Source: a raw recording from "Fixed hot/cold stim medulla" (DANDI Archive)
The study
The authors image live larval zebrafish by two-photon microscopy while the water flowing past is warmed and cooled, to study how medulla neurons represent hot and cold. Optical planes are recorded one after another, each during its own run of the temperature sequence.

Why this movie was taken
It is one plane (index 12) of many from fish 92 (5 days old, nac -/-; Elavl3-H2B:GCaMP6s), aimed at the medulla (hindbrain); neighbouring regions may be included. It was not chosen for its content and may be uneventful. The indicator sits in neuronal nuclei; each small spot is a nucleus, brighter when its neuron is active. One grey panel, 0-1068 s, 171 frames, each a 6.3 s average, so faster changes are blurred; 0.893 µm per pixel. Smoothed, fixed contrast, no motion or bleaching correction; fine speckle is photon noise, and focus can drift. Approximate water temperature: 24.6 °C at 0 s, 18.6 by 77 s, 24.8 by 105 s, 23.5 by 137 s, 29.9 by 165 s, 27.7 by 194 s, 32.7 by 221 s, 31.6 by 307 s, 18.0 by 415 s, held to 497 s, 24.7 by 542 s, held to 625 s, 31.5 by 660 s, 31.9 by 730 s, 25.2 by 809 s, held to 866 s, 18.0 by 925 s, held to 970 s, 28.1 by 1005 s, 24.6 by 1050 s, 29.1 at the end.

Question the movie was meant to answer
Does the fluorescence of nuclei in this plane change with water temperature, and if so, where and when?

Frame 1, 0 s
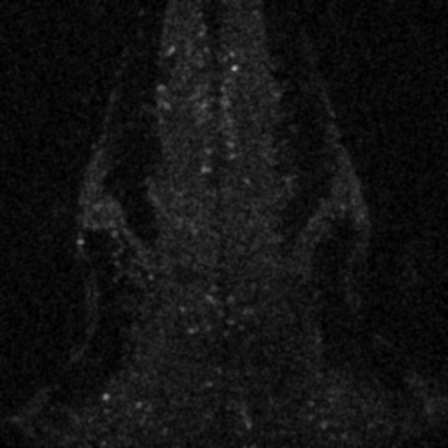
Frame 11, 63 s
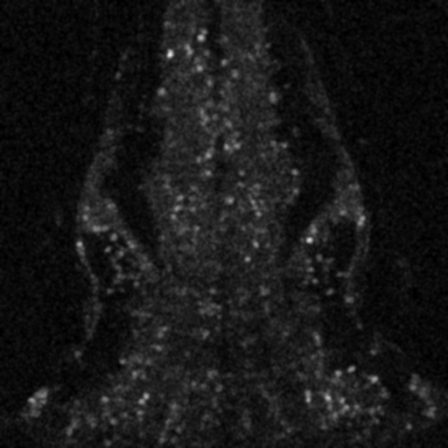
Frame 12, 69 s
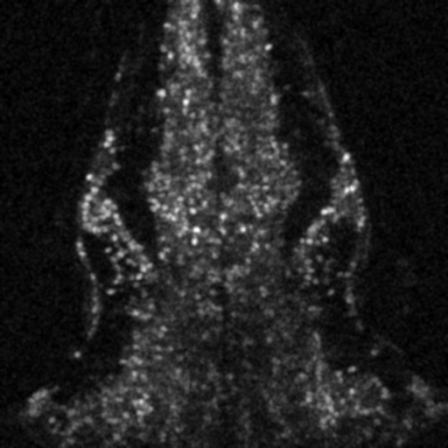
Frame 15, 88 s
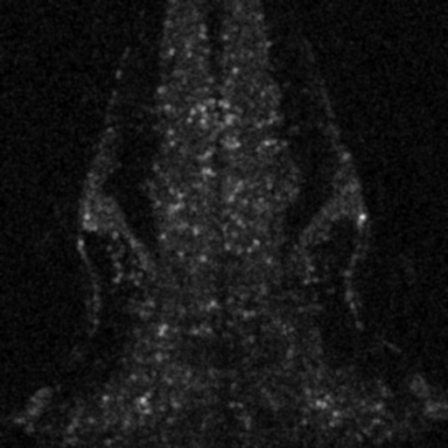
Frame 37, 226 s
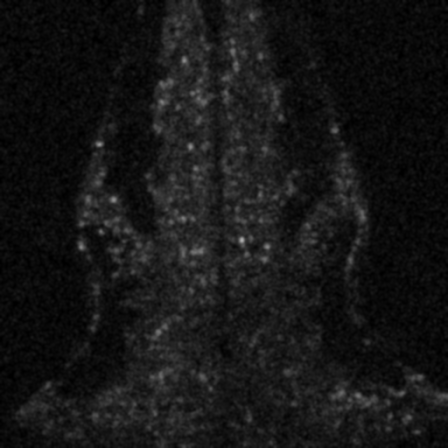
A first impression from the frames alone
Brain position seems to follow temperature reproducibly, so apparent tuning could partly be depth selection. Seen: frames in the mid-twenties (25, 119, 547, 1037 s) share one outline; hot frames (214-270, 710 s) share a longer straight cleft and altered pockets; cold frames (446-484, 942-974 s) share a strand across the flanking space and a shortened cleft. Random struggling should not repeatedly return matching outlines. Inference: thermal expansion of fish, gel or optics, or reversible posture changes. It matters because a temperature-locked depth change can make depth-specific cells look temperature-tuned across repeats, and repetition would not remove it.

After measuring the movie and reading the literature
Temperature shifts which slice of brain is imaged
When the water around this young zebrafish is made hot, its brain moves by a few micrometres in the same way each time and the microscope sees roughly the next layer of cells, which could make a small share of cells look heat-sensitive when they have only moved into view.

Some tests could not be run: beads, a dead fish, an inert label and a depth stack are absent. The cause of the movement and its size in depth are therefore untested, and the depth result rests on one pair of planes in one fish.

What is seen is clear. In fish 92 the brain picture slides along the body axis with water temperature, about 3.7 µm from cold to hot. Skin and flanks alone show the same slide, and adding simulated activity gives no more than 0.1 px. Anatomy from one half of the run identifies the temperature of 106 of 107 frames in the other half. A filter fitted to this run predicts the next plane's separate run at r 0.97, which random struggling cannot do.

Hot water also changes the layer. Of 32 hot frames, 30 look more like plane 13 at neutral temperature than like plane 12 at neutral temperature; only 2 of 50 neutral frames do. At the scale of nuclei, 21 of 21 tiles agree in both halves, and 0 of 21 neutral control tiles do. Cold behaves differently: 2 of 25 frames look like plane 13, and 26-73% of the cold change of outline could be activity. Depth is not a simple function of temperature, since frames at 24-25 °C depend on what came before, and the linear correlation is weak (0.46-0.48 in plane 12, 0.05-0.07 in plane 13).

The temperature-following shift repeats in planes 13 and 3 of this fish and in fish 91. Fish 62 goes against it (r -0.17), and plane 17 is too dark.

The consequence for tuning is smaller than the reader feared. Of the 100 strongest hot-preferring spots in plane 12, 64 repeat in the other half. Of these, 17 or 11, depending on the split, are visible in plane 13 but not plane 12 at neutral temperature, as depth selection predicts. Comparison sets give 7-9. Another 26 or 35 are in neither, as real hot responses would be. Cold brightening nearly doubles the mean and is widespread, so cold responses as a whole are unlikely to be a depth effect.

The cause is inferred: slow passive response of gel, holder, fish or optics is most likely, but posture and flow changes remain. Averaging to 6.3 s cannot create such a repeated shift. In-plane motion correction would not remove the depth part.

Axial movement that mimics tuning is known in running mice (PMC7318612). I found no report for temperature stimulation in zebrafish, but the source paper was not found. This is a new case of a known artefact, useful to analysts of this dataset and modest as biology.

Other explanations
1. Activity alone changes the apparent outline: 0.02 as the whole explanation. Against: sham activity leaves most of the hot change and gives no shift. For: 26-73% of the cold change could be activity.
2. Temperature-driven posture, muscle tone or swimming as main cause: 0.2, not excluded. For: fish differ, deformation not rigid, streaked nuclei in hot fish 62. Against: smooth and predictable between runs.
3. Flow-rate or pressure change when hot and cold water are mixed: 0.13, not excluded; flow is not recorded.
4. Random struggling or steady drift: 0.01. Against: matching sections return in both halves (106 of 107 frames).
5. Most hot or cold tuning is spurious: 0.05. Against: cold nearly doubles mean brightness (mid 21.4, cold 41.7), and only 11-17 of 100 hot spots show the depth-selection pattern.
Processing: clips are 6.3 s averages, smoothed, without motion correction. Averaging could blur fast movement but could not make a slow, repeated 3.7 µm shift or a neighbouring plane's cells appear. Our registration removed only whole-field shifts. The authors' own motion correction would remove the in-plane part but not the depth part.

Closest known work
PMC7318612 (opened, passages), the nearest: two-photon imaging in behaving mice; axial shifts of microns create false positive or negative correlations of synapses with running, found by correlating frames with a reference stack. Same: depth change linked to the variable of interest mimics tuning. Left as new: slow water-temperature stimulation in larval zebrafish, with a hot section matching the next plane. Not matched: they had an inert channel and a stack, and showed false tuning cell by cell; we did not.
PMC11329223 (opened, passages): heating and cooling stage for zebrafish embryos that also controls objective temperature to reduce gradients. The passages read report no focus displacement or neural tuning.
PMC9142688 PatchWarp (abstract only): corrects slow in-plane distortion; not temperature or depth.

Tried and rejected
Single monotonic depth-temperature curve: rejected. Frame-pair similarity against temperature difference: present in plane 12 (rho -0.35, null minimum -0.23), absent in plane 13 (0.01). Cold as a plane step: rejected (2 of 25 frames). 'All mid-twenties frames share one outline': too wide; 3 s and 823 s match the group less well (0.80-0.92). Large depth-selected share of hot tuning: not supported. Axial distance in µm: not recoverable. Plane 17: too dark.

